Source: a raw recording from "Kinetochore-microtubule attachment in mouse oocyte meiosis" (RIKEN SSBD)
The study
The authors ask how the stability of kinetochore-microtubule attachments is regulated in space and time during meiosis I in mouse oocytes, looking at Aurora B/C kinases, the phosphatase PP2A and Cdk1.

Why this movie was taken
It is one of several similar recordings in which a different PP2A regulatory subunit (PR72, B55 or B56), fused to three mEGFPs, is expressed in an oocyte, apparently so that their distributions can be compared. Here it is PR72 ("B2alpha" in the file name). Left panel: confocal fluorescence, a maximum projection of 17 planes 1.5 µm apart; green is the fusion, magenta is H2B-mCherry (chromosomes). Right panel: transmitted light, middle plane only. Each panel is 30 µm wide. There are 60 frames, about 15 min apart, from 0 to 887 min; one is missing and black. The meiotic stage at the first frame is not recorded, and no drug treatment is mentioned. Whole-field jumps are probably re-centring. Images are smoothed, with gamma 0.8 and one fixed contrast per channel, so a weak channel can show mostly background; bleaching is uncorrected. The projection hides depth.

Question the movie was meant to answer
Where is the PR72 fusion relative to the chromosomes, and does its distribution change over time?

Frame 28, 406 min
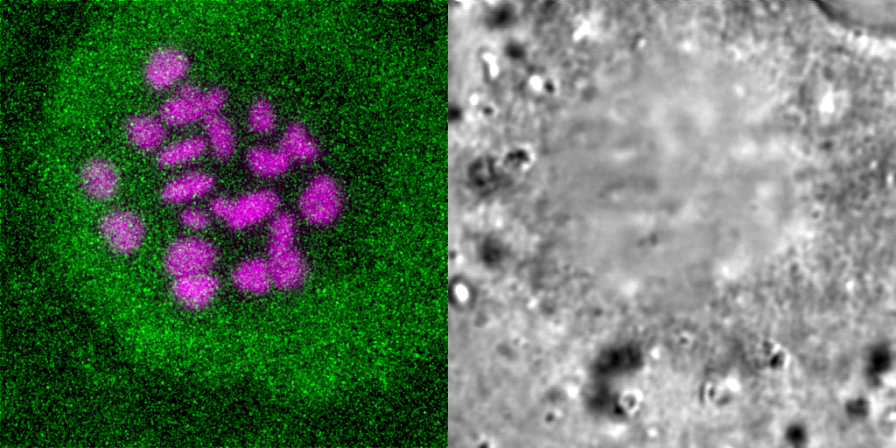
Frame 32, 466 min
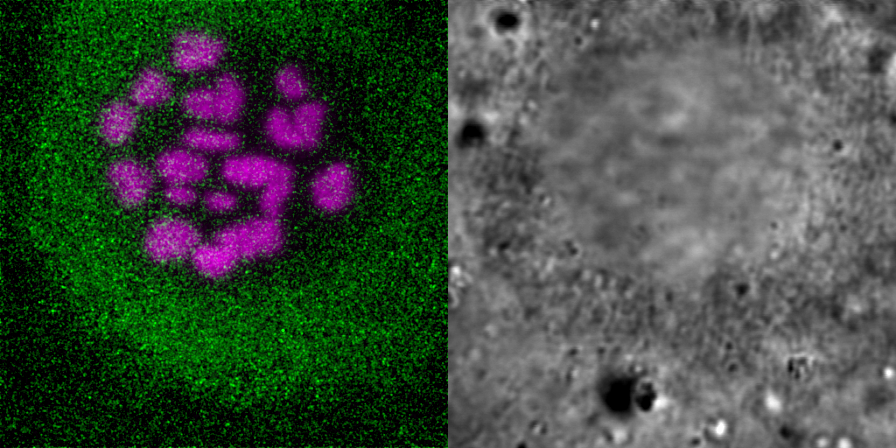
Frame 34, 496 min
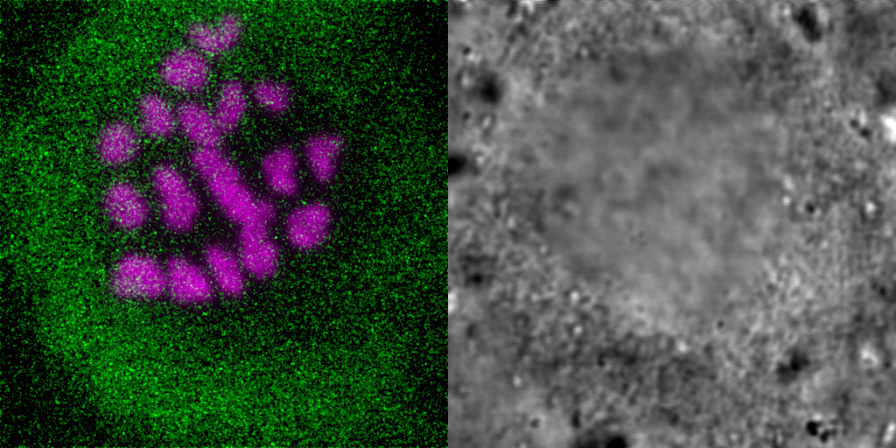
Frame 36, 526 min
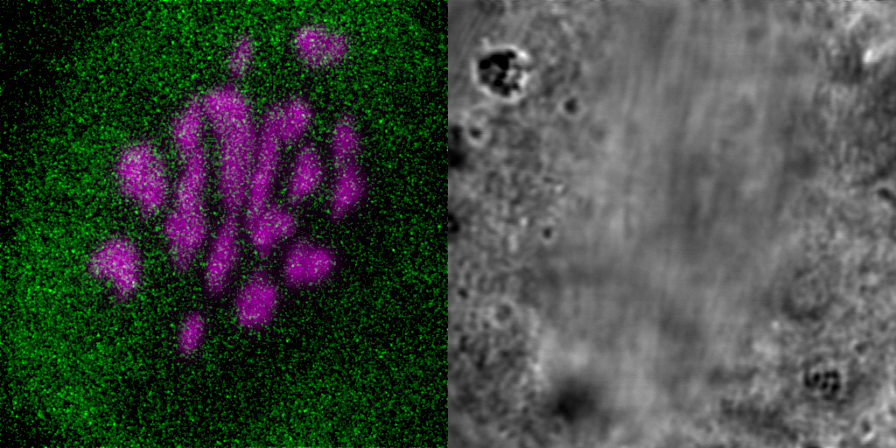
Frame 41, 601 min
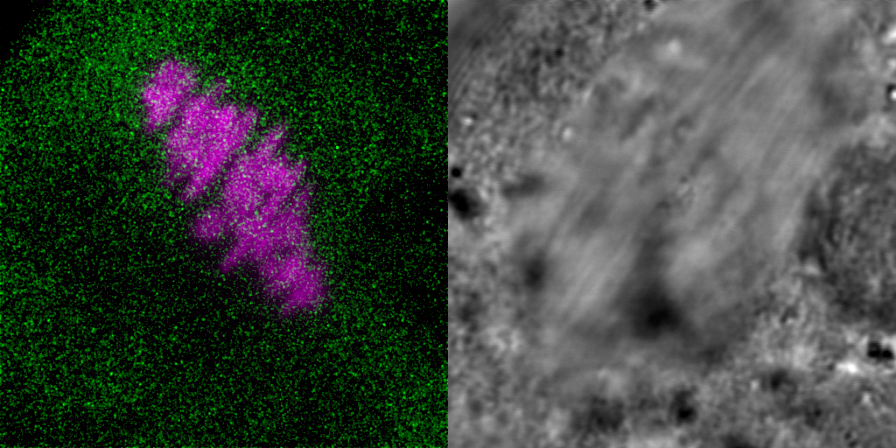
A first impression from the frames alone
The two small lobes may be homologs that separated early and went to opposite poles. Seen: two unusually small lobes stay paired for hours. Their spacing grows from about 2 µm (451 min) to 2.7 µm (466 min) and nearly 4 µm (481 min), and then the pair cannot be followed. At 526 min two equally small, narrow bodies lie beyond the two ends of the array, roughly 19 µm apart along the newly visible fibres. Inference: one small bivalent may have come apart before anaphase, each homolog moving toward a different pole. A univalent cannot bi-orient normally in meiosis I, so this could also explain the later excursions and the missing anaphase. Against it: at 195 min I count about 19 bodies with the pair as one and about 20 with it as two, so the lobes could be two small bivalents. Identity is lost between 481 and 526 min, with 15 min sampling and projection.

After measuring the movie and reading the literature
A small chromosome pair may split too early
In one of six mouse egg cells examined, a small pair of matched chromosomes moved apart just before the spindle lengthened, and 45 minutes later two bodies of about the right size lay near opposite ends of the spindle, but the two chromosomes could not be followed in the frames between, so the early split is likely rather than shown.

In mouse meiosis I, homologs should stay joined as 20 bivalents until anaphase. The first reader suspected that one small pair came apart early. The decisive test, following each lobe to the pole, failed: both are lost at 496-511 min. A count of 21 bodies after the split could not be obtained either (19 with overlap), and independent kinetochore movement cannot be tested in this movie.

The lobes are probably the two homologs of one bivalent. At 165-180 min they form one rod, and by eye the array has 20 bodies with the rod counted once; watershed agrees at frame 13 but gives 18-20 at frames 14-17, where bodies merge. Each lobe holds 1.6-2.0% of the H2B signal, less than the smallest intact body, mostly 2.3-2.9%. With a stricter contour, clean lobes are 1.21-1.55% and the smallest bivalent 1.84-2.17% in 10 of 10 frames.

A constriction is not separation. For over four hours the lobes stay 1.7-2.7 µm apart with fluctuating signal between them, and a pair in oocyte L4 looks alike without reaching the poles in the frames seen. The change comes late: 1.81 µm at 451 min, 2.91 at 466, 4.08 at 481, with signal between them down to 9% of peak. Only 481 min clearly leaves the earlier range, and rotation could add to it in projection.

At 526 min two small bodies lie 19.1 µm apart on opposite sides of the array. Half-peak content (1.50 and 1.60%) is below the smallest bivalent's (1.84%). Against this, the lower body is intermediate at a lower threshold (2.15%), their peaks differ, and the fit that places the smallest bivalent elsewhere is loose. Later a small body leaves the plate on alternating sides, and two do at 842 min, as univalents would; their sizes do not identify them.

I put premature separation at about 60%, for one pair in 1 of 6 oocytes. The rivals are other small bivalents at the poles (20%) and a hyperstretched, connected pair (15%). Whether univalents cause the missing anaphase is untested; the spindle was already late, and L7, with no visible univalent, also appears to finish late.

None of 5 other movies showed it in sampled frames. The source abstract does not mention it; the paper was unavailable. Sakakibara et al. (PMC4507009) filmed the same sequence in aged mouse oocytes. Only the timing, during late bipolarization, would be new, and mouse age is unrecorded: a new case of a known kind.

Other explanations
1. The 526 min bodies are other small bivalents, mono-oriented or uncongressed, with the lobes hidden in the array (about 20%). For: the gap; threshold-dependent content; single bodies leave the plate in L7. Against: half-peak content 1.50-1.60% versus 1.84% for the smallest bivalent.
2. Hyperstretched but still connected bivalent at 526 min (about 15%). For: PMC4507009 describes such pairs with no visible H2B between them, and defines hyperstretching as over 12 µm. Against: later one-sided excursions, if they are the same chromosome.
3. Two small bivalents side by side (about 3%). Against: the rod, the content and the count of 20.
4. Imaging artefact (about 2%). Saturated pixels under 0.4% per frame; the only black frame is 58. Projection cannot create two bodies 19 µm apart, but it can hide a lobe behind others, fake a change in 2D spacing by rotation, and bias H2B content.
Missing anaphase: univalents as its cause are untested. Elongation was already about 8 h after NEBD, before the bodies lay apart, so slow bipolarization, overexpression or light damage could underlie both. L7, with no visible univalent, also appears to finish late (frames 58-60).

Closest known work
Nearest: PMC4507009 (opened by passages; Sakakibara 2015). Same: live H2B-mCherry in mouse oocytes; bivalents hyperstretch, lose visible H2B in the middle, then split into univalents that oscillate independently. Different: 16-month-old mice, kinetochores tracked in 3D, separation after metaphase stretching; 0/167 young oocytes had segregation errors. Here mouse age is unrecorded, PR72 is expressed, and separation would come during late bipolarization. Left as new: only that timing, in one oocyte.
PMC4755749 (opened by passages; Zielinska 2015): gapped bivalents and univalents in human oocytes, more with age. Same end state; human.
PMC12457643 (opened by passages): Kif11 haploinsufficiency impairs spindle elongation and delays or blocks anaphase; its discussion links premature separation to bipolar pulling. The passages read report no univalents of its own.
PMC12214816 (abstract opening only): delayed bipolarization after MPS1 inhibition.
PMC3220673 (title and opening only): a single bivalent can inhibit polar body extrusion.

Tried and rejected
Automatic lobe tracking with phase correlation jumped to neighbours at frame 15; manual seeds with centroid refinement replaced it. Half-peak contours that merged with neighbours (one or both lobes at frames 24, 26, 32, 33) were ignored. The centroid routine collapsed on L4 frames 22 and 24 and was unreliable at 31; only 18, 23 and 28 are used. Later excursion bodies cannot be identified by size: low-threshold areas of 4.1-4.4 µm² match the smallest bivalent, and half-peak content of 1.88-2.34% is above the lobes, though plate overlap lowers the total it is divided by.

